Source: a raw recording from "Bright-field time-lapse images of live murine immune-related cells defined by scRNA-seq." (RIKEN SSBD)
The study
The depositors filmed single live mouse cells in bright field (Nikon Ti2-E, 20x objective), then isolated each with an automated cell picker and profiled it by single-cell RNA sequencing, which gave its type. One set covers three cell lines (T cell, leukemia, hematopoietic progenitor); the other covers primary peripheral blood mononuclear cells (CD4+ T, CD8+ T and B cells).

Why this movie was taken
It is one of many recordings in the blood cell set, pairing a live image series with a sequencing-based identity; it was not chosen for any event and may be uneventful. It shows one primary CD4+ T cell. No treatment, stimulus or control is recorded; medium, temperature and substrate are unknown. There is no fluorescent marker: grey levels are optical contrast in one focal plane and change with focus. 30 frames, 1 min apart, 0 to 29 min. The field is 32 x 32 µm, enlarged 4x from 100 x 100 pixels (0.08 µm per pixel as shown), so fine detail is limited; contrast is fixed and no frames were dropped or averaged. The crop appears re-centred on the cell in each frame (inferred), so travel across the dish cannot be read.

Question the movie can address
How do the outline, size and internal texture of this cell behave over 29 min, if they change at all?

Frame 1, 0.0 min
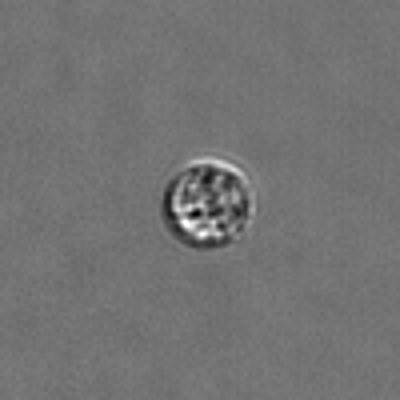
This primary mouse CD4+ T cell is at rest in shape: a rounded lymphocyte about 7 µm across, with a smooth, nearly circular outline and no lamellipodium, trailing uropod or bleb. That size fits a small, unactivated lymphocyte, since activated T cells usually enlarge over many hours, but size alone cannot establish its state.

In such cells, a nucleus packed with condensed chromatin fills most of the volume, leaving a thin rim of cytoplasm with a few mitochondria and vesicles. Beneath the membrane, an actomyosin cortex, tied to it by ezrin-family proteins, holds the sphere under tension. Chemokine, adhesion or antigen-receptor signals can break that symmetry, driving actin growth at one side and contraction at the other; here no such stimulus is recorded.

The coarse mottling inside probably combines chromatin clumps, the nuclear edge and organelles, which unlabelled bright field cannot separate. The one-sided shading at the rim is largely optical, so I do not read it as polarity. The distinct, unbroken edge suggests an intact cell, though it does not prove viability. The next 29 min test whether the cortex keeps this sphere, polarises or blebs, whether volume holds, and whether the contents rearrange.

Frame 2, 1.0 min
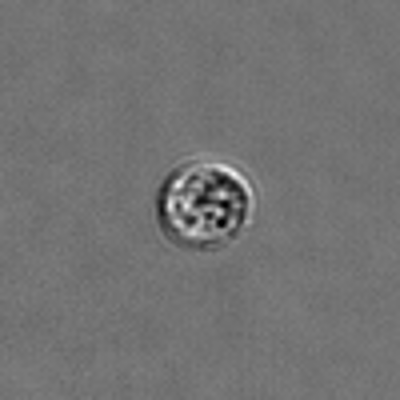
The T cell keeps its rounded form, while the pattern inside it changes almost completely within one minute. Few of the earlier patches can be matched to the new ones. Condensed chromatin in a living interphase nucleus usually shifts only by fractions of a micrometre in that time, so wholesale chromatin remodelling is an unlikely cause. More probably, the loosely held cell rolled, or the focal plane now cuts it at another depth; mitochondria and vesicles moving in the thin cytoplasm could add smaller changes.

The outline looks slightly broader, but a fainter edge and a more distinct outer ring accompany this, so a focus change could account for it and I do not infer swelling. The cell shows no clear bleb or leading edge, and the small irregularity along its lower rim is too slight to call a protrusion. Cortical tension therefore still appears balanced around the cell, with no sign of polarisation.

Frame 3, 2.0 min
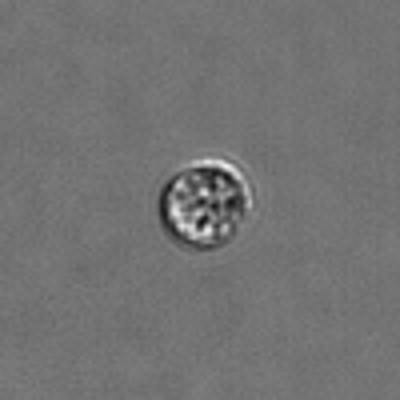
The T cell stays rounded, and the apparent broadening at 1 min has reversed: its edge is crisp again and about 7 µm across. A lymphocyte can exchange water within a minute, but the outer ring faded along with the change, so a focus shift remains the simpler explanation and volume was probably steady. The irregularity on the lower rim has also gone, so it gives no evidence of a growing actin-driven protrusion.

The contents look rearranged once more, with few patches traceable from a minute ago. This second reshuffle inside a nearly constant outline favours a weakly attached cell that rolls or tilts, or repeated focus drift, over chromatin reorganisation; single-plane images cannot separate the first two.

The rim at the lower right is faint and slightly flattened. That could be a minor cortical irregularity or just lost edge contrast, and without any extension beyond the outline I do not read it as polarisation.

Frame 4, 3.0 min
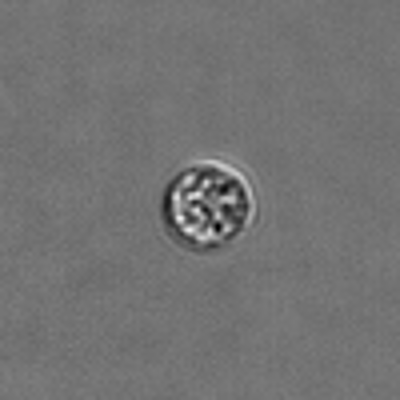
The T cell holds its rounded shape and its width of about 7 µm while its contents are reshuffled a third time. The rim that was faint and slightly flattened at 2 min is now a continuous curve, so it was a passing change in contrast or a trivial cortical irregularity, not the start of polarisation.

A prominent dark patch near the lower rim may be last minute's patch displaced by about 1 µm, but most of the pattern cannot be matched. Tumbling would explain this without any active remodelling. By calculation, thermal motion alone could turn a free sphere this size in water by roughly 30 to 40° per minute about each axis, though drag from the dish floor or adhesion would reduce that. The cell is therefore probably loosely held, with no firm integrin-based spreading apparent. Its softer edge suggests that a small focus shift also contributes, and organelle movement within the cytoplasm remains possible.

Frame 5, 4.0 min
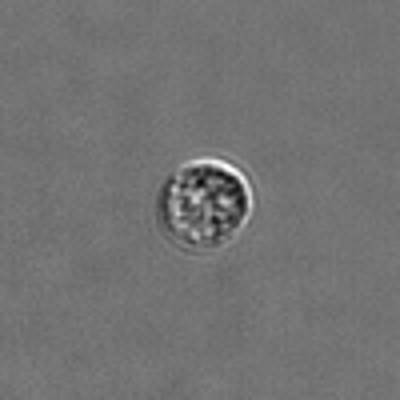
The T cell stays a sphere about 7 µm across, and its contents are rearranged a fourth time. A bright patch toward the right side, another left of centre and a dark patch in the lower right lie near similar ones of 3 min, but in so coarse a texture such resemblances arise by chance: the two patterns as a whole agree no better than those of frames several minutes apart. They therefore do not show that the cell stayed put, and tumbling of a loosely held cell, or a new focal depth, remains the likelier reading. The brighter upper-right rim and clearer outer ring show that the focus did change in this minute, so optics contributes.

At the upper left, the rim shows a small notch where its bright and dark arcs meet. This could be a shallow dent in the cortex or merely the contrast crossing over. Nothing extends beyond the outline, so the cell shows no bleb or leading edge, and its cortical tension still appears balanced.

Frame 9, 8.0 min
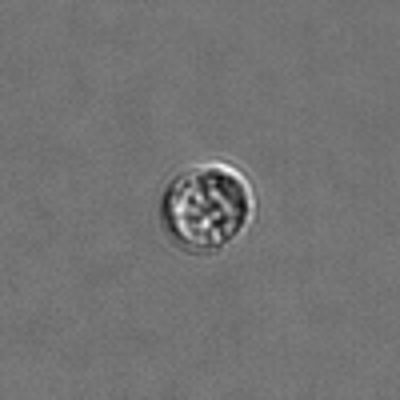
The T cell keeps its spherical form and stays about 7 µm across through these four minutes, so its volume and balanced cortical tension have probably held steady. It extends no lamellipodium, uropod or bleb.

From 6 to 7 min its contents turn almost as one body. The whole inner pattern, including two dark patches below the centre, rotates about 18° counterclockwise as viewed, while the bright and dark arcs of the rim stay where they were. Chromatin remodelling would not carry every clump through the same angle, and a focus change would not rotate them, so the cell, or at least its nucleus, rotated. The rim shading, which did not follow, is set by the illumination rather than by polarity. A turn of this size is within what thermal motion could give a loosely held cell, though gentle flow or active nuclear rotation is possible.

The pattern is lost from 4 to 5, 5 to 6 and 7 to 8 min. In the last step the rim shading barely changes, so a large focus shift is not needed to scramble the contents; a tilt out of the focal plane or organelle movement could do so. The notch noted at 4 min is probably optical, since it fades by 6 min and similar irregularities return where the rim shading reverses.

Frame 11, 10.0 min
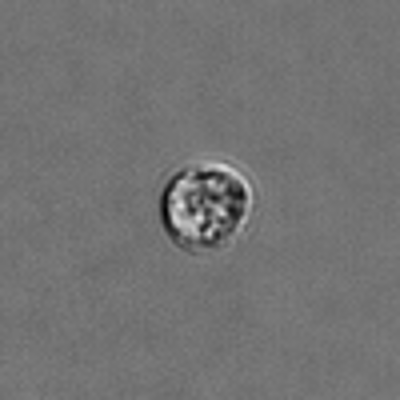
The T cell remains a nearly round lymphocyte about 7 µm across, with no sustained polarity, while its contents are rearranged at both one-minute steps. The oblique streak seen at 8 min does not persist as such. At 9 min a curved bright band lies right of centre, roughly parallel to the nearby rim, and by 10 min the cell shows coarse patches again. The band could be the streak tilted by a turn of the cell, or part of the nuclear edge briefly in focus, but I cannot trace it securely. A long-lived, fixed organelle arrangement is not supported, and rocking plus focus shifts still fit best.

The cell's lower-right margin is faint at 9 min and slightly flattened at 10 min, much as at 2 min. A lasting cortical dent would be expected to travel with a turning cell, so its return at the same place, where the rim shading crosses over, points mainly to optics. A mild, transient cortical relaxation remains possible, but nothing extends outward as a bleb or lamellipodium.

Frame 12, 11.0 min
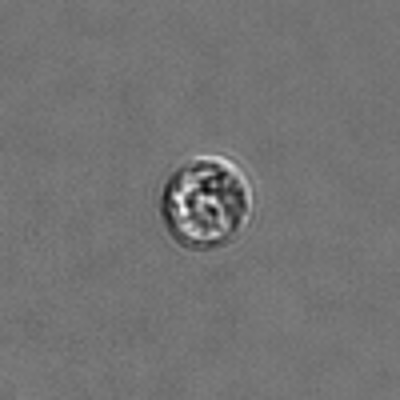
The T cell stays rounded and about 7 µm across, so cortical tension and volume show no clear change, while its contents take on a more ordered look. A curved bright boundary now sets off a grey band, somewhat under 1 µm wide, along the lower and lower-left rim. This could be thin cytoplasm beside the nuclear edge, since small lymphocytes often hold the nucleus off-centre. But a dark-grey band of about this width has lined that side since the start, so it is probably the shaded half of the rim, and I would read it as cytoplasm only if it moved round as the cell turned.

Near the centre, a hooked bright band now curves around a dark patch, perhaps a fold in the nucleus or a gap between chromatin clumps. A bright patch on the left and a dark one beside it resemble those of 10 min, but the pattern as a whole matches too weakly to tell a small tilt from a full roll. The lower-right margin looks less flattened, and the cell extends no bleb or lamellipodium.

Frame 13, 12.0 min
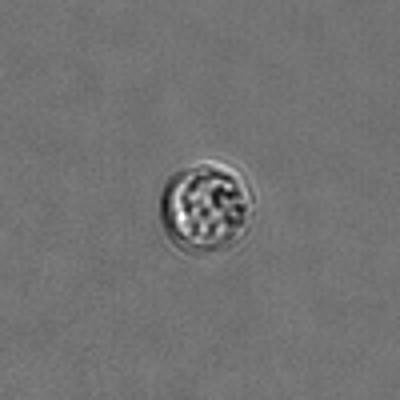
The T cell stays rounded and about 7 µm across, with no bleb or leading edge, while its contents form smaller patches that mostly cannot be matched to those of 11 min. The hooked central band is gone. A tilt, a new focal depth or both would explain this.

The grey band along the left and lower-left rim looks more conspicuous, with a smooth curved bright boundary inside it. I had asked for this band to move before reading it as cytoplasm beside an eccentric nucleus, and it has not clearly done so: it is still about 1 µm wide on the left, as in earlier frames, and still centred on the same side of the cell. A structure fixed in the cell should travel when the contents turn, so the shaded half of the rim is the better explanation. The nucleus may still be off-centre, but this band does not show it.

The right margin looks straighter, with a short dark line just outside it. This could be a slight cortical ruffle or a fringe; only its persistence or outward growth would suggest an actin-driven protrusion.

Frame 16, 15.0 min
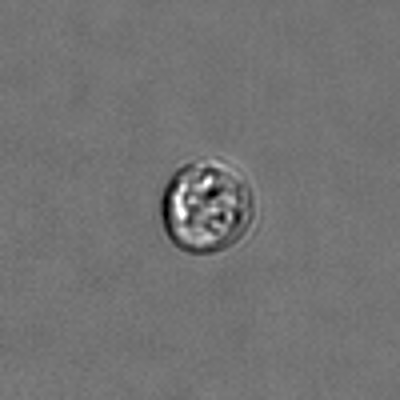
The T cell stays a rounded sphere about 7 µm across through these three minutes, and in one of them its contents visibly turn. From 13 to 14 min the inner pattern, including a dark patch with a bright neighbour in the upper right and another dark patch on the left, rotates together by about 30° counterclockwise as viewed, the same sense as the smaller turn from 6 to 7 min. Clumps that keep their spacing while turning mean that the cell, or its nucleus, rotated as a body and that the chromatin was not rearranged. The angle is within what thermal motion could give a weakly attached cell; flow or active nuclear rotation cannot be excluded.

The rim shading changes strongly over the same minute, the lower-left rim darkening, yet the pattern survives. A focus shift of that size is therefore not enough by itself to scramble the contents. From 12 to 13 and 14 to 15 min the pattern is lost, as a turn out of the focal plane would cause.

By 15 min a grey band about 1 µm wide lies along the right and lower-right margin. It appears as the bright upper-right rim fades, so I read it as rim optics rather than cytoplasm carried round by a rolling nucleus. The short line outside the right margin at 12 min neither persists nor grows, which argues against an actin-driven protrusion.

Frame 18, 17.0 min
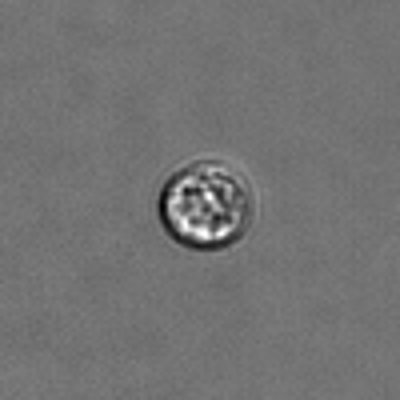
The T cell keeps its rounded form, about 7 µm across, while its contents are rearranged at both one-minute steps. Its cortex still seems evenly tensed, and with no bleb, lamellipodium or uropod the cell shows no sign of answering a polarising cue. From 16 to 17 min the rim shading hardly changes although the contents do, so a tilt of the loosely held cell, or movement inside it, explains this step better than a large focus shift.

By 17 min the mottled interior sits toward the lower left, bounded at the upper right by a dark curved line, with a smoother grey crescent between it and the top and right margins. This could be cytoplasm beside an off-centre nucleus. However, the bright upper-right rim has almost vanished over these minutes while the opposite rim is at its darkest, fine parallel fringes lie along the right side at 16 min, and the crescent lies where the shading is faintest. Optics is the safer reading.

An oblique bright streak about 2 µm long now crosses the centre, resembling that at 8 min. It could be a recurring nuclear fold or gap between chromatin clumps, but chance resemblance is equally possible.

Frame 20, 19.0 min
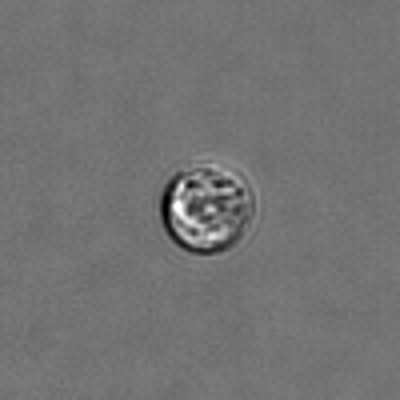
The T cell remains essentially spherical, about 7 µm across, while its contents change in both minutes, though not equally. From 17 to 18 min, three bright patches along the lower margin keep nearly the same spacing and position, but the pattern at the centre is replaced. The patches may be surviving structures near the cell edge, or bright relief just inside the dark rim, which has been strong since 14 min; they do not show that the whole cell held still. By 19 min the rest is lost too, consistent with irregular rocking, a focus shift or both.

At 18 min the body looks slightly wider than tall, with a bright, structureless crescent along its upper-right edge. This could be organelle-poor cytoplasm or a very shallow membrane lift, but it fades within a minute without growing outward, so rim optics is the safer reading and I do not call it a bleb.

By 19 min, a bright curved boundary sets off a band on the lower left. Moving one cytoplasmic crescent there from the upper right would need about a half-turn in a minute, more than thermal rotation would usually give. That further weakens the rolling-nucleus reading.

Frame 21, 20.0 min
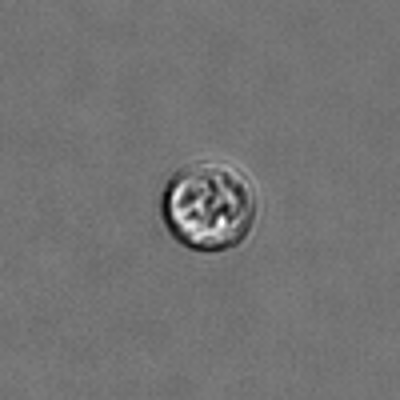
The T cell remains a sphere a little over 7 µm across, while its contents are reshuffled again within a minute. The curved boundary and lower-left band seen at 19 min are gone. Coarse, mostly oblique dark patches now fill the middle, and few can be matched to earlier ones. A band that vanishes this quickly is unlikely to be a fixed cytoplasmic crescent seen from a constant angle, so the cell has probably tilted, the focus has moved, or both.

A smoother grey zone now separates the mottled contents from the upper-left margin. It could be organelle-poor cytoplasm, but it lies where the rim shading fades, so I do not use it to track the nucleus.

The lower-right margin has a tiny kink, close to where earlier irregularities came and went. Without outward growth it is no evidence of a bleb or actin-driven protrusion, and the cortex still appears evenly tensed.

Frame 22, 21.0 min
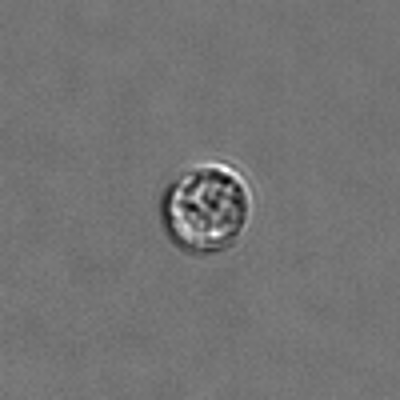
The T cell stays a sphere about 7 µm across, so its volume and cortical tension show no clear change, while its contents again shift within a minute. The coarse oblique patches of 20 min give way to a finer mottle that now reaches the upper-left margin, where the smoother grey zone lay. That zone was therefore not a fixed pocket of organelle-poor cytoplasm seen from a constant angle. A bright spot in the lower right may have moved about 1 µm toward the lower margin; if it is the same structure, a turn of roughly 20° could carry it there, within the range of passive rocking, but the match is weak.

A bright crescent returns along the upper-right edge, much as at 18 min, while the opposite dark rim softens. This paired change suggests a focus shift rather than a membrane lift. The lower-right kink is gone, and the small step at the upper left lies where the rim shading ends, so neither supports blebbing or an actin-driven protrusion.

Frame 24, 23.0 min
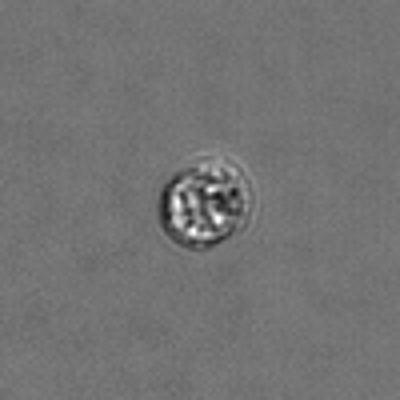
The T cell takes on a slightly angular outline, so a small local loss of cortical balance is possible, but it does not extend a measurable protrusion. At 22 min its upper-right side forms a blunt shoulder while the lower-right margin flattens. By 23 min a pale, lumpy zone about 1 µm deep lies beyond a dark arc at the upper right.

A bleb or an actin-driven front would lengthen the cell on that side. Instead its length along that axis stays within the range of earlier minutes, and the asymmetry comes mainly from its being slightly narrower across. The bright upper-right rim also fades sharply from 22 to 23 min, much as it did around 15 to 17 min, when pale fringed zones appeared on the same side. The cap is therefore probably largely optical. A shallow bleb, where membrane lifts from a weakened cortex, or a low ruffle remains possible but unproven.

The contents rearrange again at both steps, as they would if the cell tilted. Persistence or growth of the shoulder would indicate polarisation; quick rounding would fit a tilt, a focus shift or a transient bleb or ruffle.

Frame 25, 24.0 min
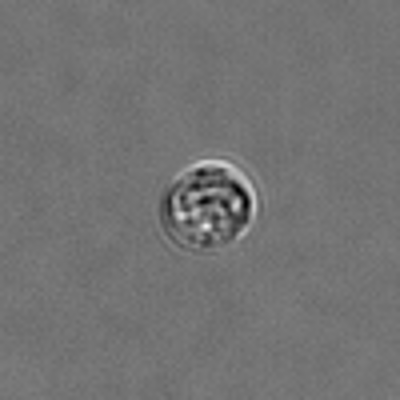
The T cell has a nearly round outline again, about 7 µm across, so the angular shape of 22 to 23 min did not develop into polarity. The pale, lumpy zone is gone within a minute, and a smooth, structureless crescent roughly 0.5 µm thick follows the upper-right margin instead. If that zone was a bleb or ruffle, its disappearance is quick but not unreasonable: in other cells, a cortex reassembles under a bleb's membrane and retracts it over 1 to 2 min (PMC4632591).

Optics explains it at least as well. The upper-right rim has brightened again while the dark rim on the opposite side has faded into fine fringes, the largest one-minute change in rim shading of the recording so far. A tilt with defocus could have produced most of the apparent cap, so I do not infer that the cortex was weakened.

The contents rearrange again, with dark bands now curving roughly parallel to the top margin. They could be nuclear folds or edges of chromatin clumps brought into view by a turn, or partly defocus fringes.

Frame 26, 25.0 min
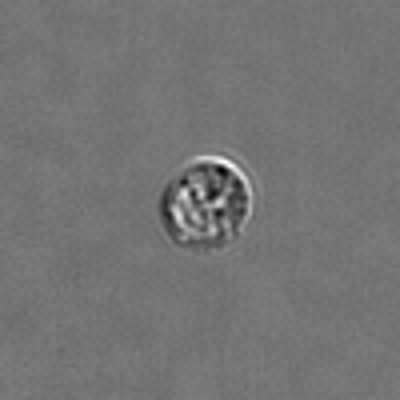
The T cell shows no front, uropod or bleb, and the pale cap seen at 23 min does not return. That argues further against polarisation: a T cell committing to a front would be expected to keep building actin on that side. The smooth crescent at the upper right has narrowed to a thin, bright rim, which fits a focus shift.

The cell's lower margin is faint and slightly flattened where the rim contrast fades, as it has been before. This makes the outline look about as elongated as at 22 min, although nothing protrudes. Lost edge contrast can thus mimic that earlier asymmetry, and I infer no cortical relaxation.

The contents are rearranged again, and the dark bands that curved parallel to the top margin are gone. Oblique bright streaks now run along the lower left, with a grey band about 1 µm wide between them and the rim. Folds or gaps in the chromatin beside thin cytoplasm could look like this after a tilt, but the shaded half of the rim lies there too, and one plane cannot separate them.

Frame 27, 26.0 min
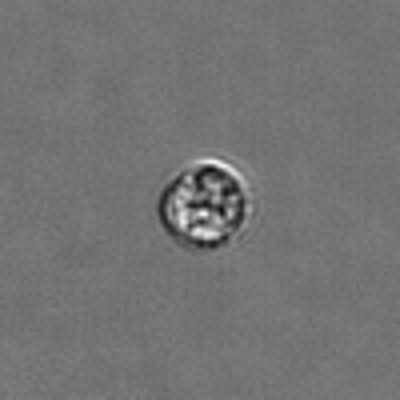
The T cell stays rounded and about 7 µm across, with no new cap, bleb or leading edge. Three minutes after the brief angular shape, its cortex shows no lasting polarity. The lower margin that was faint and flattened at 25 min is again a distinct curve, supporting lost contrast rather than cortical relaxation. The left and lower rim is darker and sharper, which fits a focus shift, while the width is essentially unchanged, so the cell shows no sign of losing or gaining water.

The contents are rearranged once more. The oblique streaks and the grey band at the lower left are gone, so that band was not a fixed rim of cytoplasm seen from a constant angle. A dark bar about 3 µm long now crosses the centre, with a bright patch against the lower margin. These could be chromatin clumps and the paler gaps between them, brought into view by a tilt or new focal depth. The upper-left margin looks straighter, but it lies where the rim shading reverses, so I do not read it as a dent.

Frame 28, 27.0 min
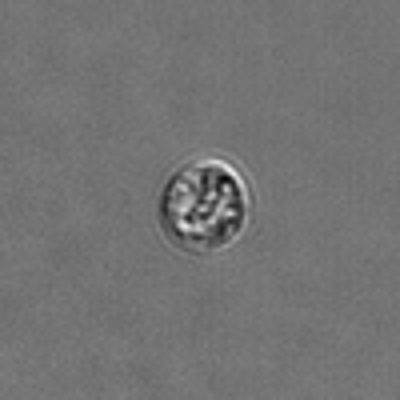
The T cell keeps its rounded form, about 7 µm across, so its volume and cortical tension show no clear change, and four minutes after the brief asymmetry there is still no front, uropod or bleb. The dark left and lower rim has softened while the outer rings have strengthened. That reverses the change at 26 min and fits a focus shift better than swelling.

The contents are again largely rearranged. The central dark bar has given way to smaller patches, with an oblique bright streak about 2 µm long right of centre, and the bright patch near the lower margin may have moved roughly 1 µm to the left. If it is the same structure, a modest rock of a loosely held cell could carry it there, but the match is weak.

A thin grey zone now lies beneath the mottled contents. It could be organelle-poor cytoplasm beside the nucleus, but such zones have come and gone with focus, so I do not use it to locate the nucleus.

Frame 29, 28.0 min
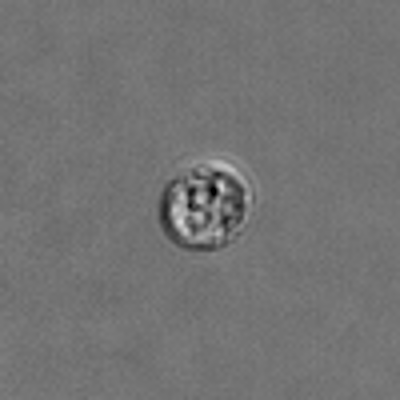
The T cell stays a rounded body about 7 µm across, but its upper margin is less even than a minute ago, so a slight local disturbance of the cortex is possible. A small looped contour about 1 µm wide sits at the top, beside a notch in the upper-left rim, and a smooth crescent just over 0.5 µm thick caps the upper right. This is the side that looked shouldered at 22 to 23 min, so a small ruffle or membrane fold could have formed there. However, the notch lies where the rim shading reverses, and the bright upper-right rim has dulled as the outer rings weakened, which points to a focus shift. The outline looks about as elongated as it did at 22 and 25 min, again by being narrower across rather than longer. I do not call it a bleb or renewed polarity.

The contents mostly change. Two dark patches in the upper half resemble some of 27 min, but the pattern as a whole matches no better than distant frames do, so I cannot measure a turn. The faint lower-right edge resembles earlier losses of contrast.

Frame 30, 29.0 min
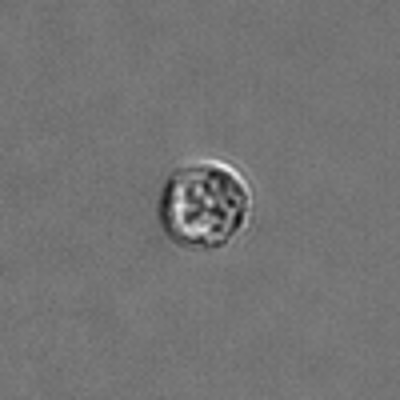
The T cell ends the recording as it began, a rounded body about 7 µm across, with no front, uropod or bleb. The looped contour and notch at its top are gone after one minute, so any ruffle or fold there was short-lived. The upper-right crescent has narrowed into a brighter rim, which fits a focus change better than membrane growth. A small new step in the lower rim does not extend beyond the outline, so it is no evidence of protrusion.

The contents change again, into finer patches with few secure matches, although a bright zone still lines the left side. It may be a persisting structure or part of the rim's optics.

Over 29 min, the cell probably kept its volume and cortical tension nearly steady while it turned irregularly in place. The two minutes in which its contents rotated together, 6 to 7 and 13 to 14 min, are the clearest evidence; in the others a tilt, a focus shift or organelle movement hid the connection. The angular outline of 22 to 23 min and the small loop at 28 min hint only weakly at cortical activity. This fits a quiescent lymphocyte, but shape alone cannot establish activation state or viability.

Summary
This primary CD4+ T cell behaved as a small, round, probably loosely held lymphocyte, about 7 µm across from 0 to 29 min. That is close to the 7.4 µm implied by the mean volume of freshly isolated human T cells, which nearly triple in volume after a week of activation (PMC10225623). In such cells, a contractile actomyosin cortex tied to the membrane keeps the surface round, and a large nucleus of condensed chromatin fills most of the volume within thin cytoplasm. A chemokine, adhesion or antigen-receptor signal can break that symmetry into an actin-rich front and a contractile rear. This cell formed no lasting front, uropod or clear bleb, whereas two other CD4+ T cells filmed in the same way pushed out knobs within minutes.

Its contents turned as one body in two of the 29 one-minute steps: about 18° from 6 to 7 min and about 30° from 13 to 14 min, both counterclockwise as viewed, while the rim shading did not follow. In the other steps the pattern as a whole could not be securely matched, though patches along the lower margin seem to carry over from 17 to 18 min. At 22–23 min the outline looked angular, with a pale cap at the upper right, but the cell was no longer than in earlier minutes and looked round at 24 min. A small looped contour at the top at 28 min was gone by 29 min.

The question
The movie answers this partly. Outline and apparent size are the clearest: the cell is nearly circular and about 7 µm across at 0, 8, 17, 24 and 29 min. From 14 to 20 min its lower-left rim was darker, its upper-right rim mostly fainter and its apparent width about 2% greater, but this largely reversed at 21 min, so a change of focus or of the cell's height explains it better than swelling. Slight extra elongation at 22, 25 and 28 min came from narrowing or lost edge contrast, not extension. Diameter does not measure volume well, because a 5% error in width is about 15% in volume. Modest swelling or shrinkage would therefore be missed.

Internal texture changes at every step. The two matched turns show that rotation of the cell or its nucleus causes part of this. Focus is unlikely to be the whole cause: the contents were scrambled in minutes when the rim shading barely changed (7–8 and 16–17 min) and survived one when it changed strongly (13–14 min). One plane at one-minute intervals still cannot separate tilting, focus drift and organelle motion elsewhere. Activation state and viability also remain open.

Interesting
1. The contents rotate within an unchanged outline. By calculation, thermal motion alone could turn a free sphere of this size by up to about 40° per minute about each axis, so weak adhesion could explain both the two turns and the loss of the pattern at other times. I am fairly confident that something rotated, but not whether it was the cell or its nucleus, or whether flow helped. Imaging every few seconds with z-stacks, a nuclear dye and sparse surface beads, on ICAM-1 and on a non-adhesive surface, would decide: beads turn only if the whole cell does.

2. The angular outline at 22–23 min was gone a minute later. It could be a shallow bleb or an actin ruffle, but the cell did not lengthen and the rim shading changed at the same time, so confidence is very low. Membrane and F-actin reporters imaged every few seconds would separate these: a bleb should start without actin, a ruffle with it. Inhibiting myosin II or Arp2/3 would then test the mechanism.

3. Smooth bands beside the mottled contents (11–12, 15, 17 min) might have been cytoplasm beside an off-centre nucleus. The left and lower-left band, however, was about 1 µm wide throughout and did not travel when the contents turned, and the right-hand ones appeared as the rim shading changed. They are probably optical. Nuclear and mitochondrial dyes in three dimensions would show where the nucleus really sits.

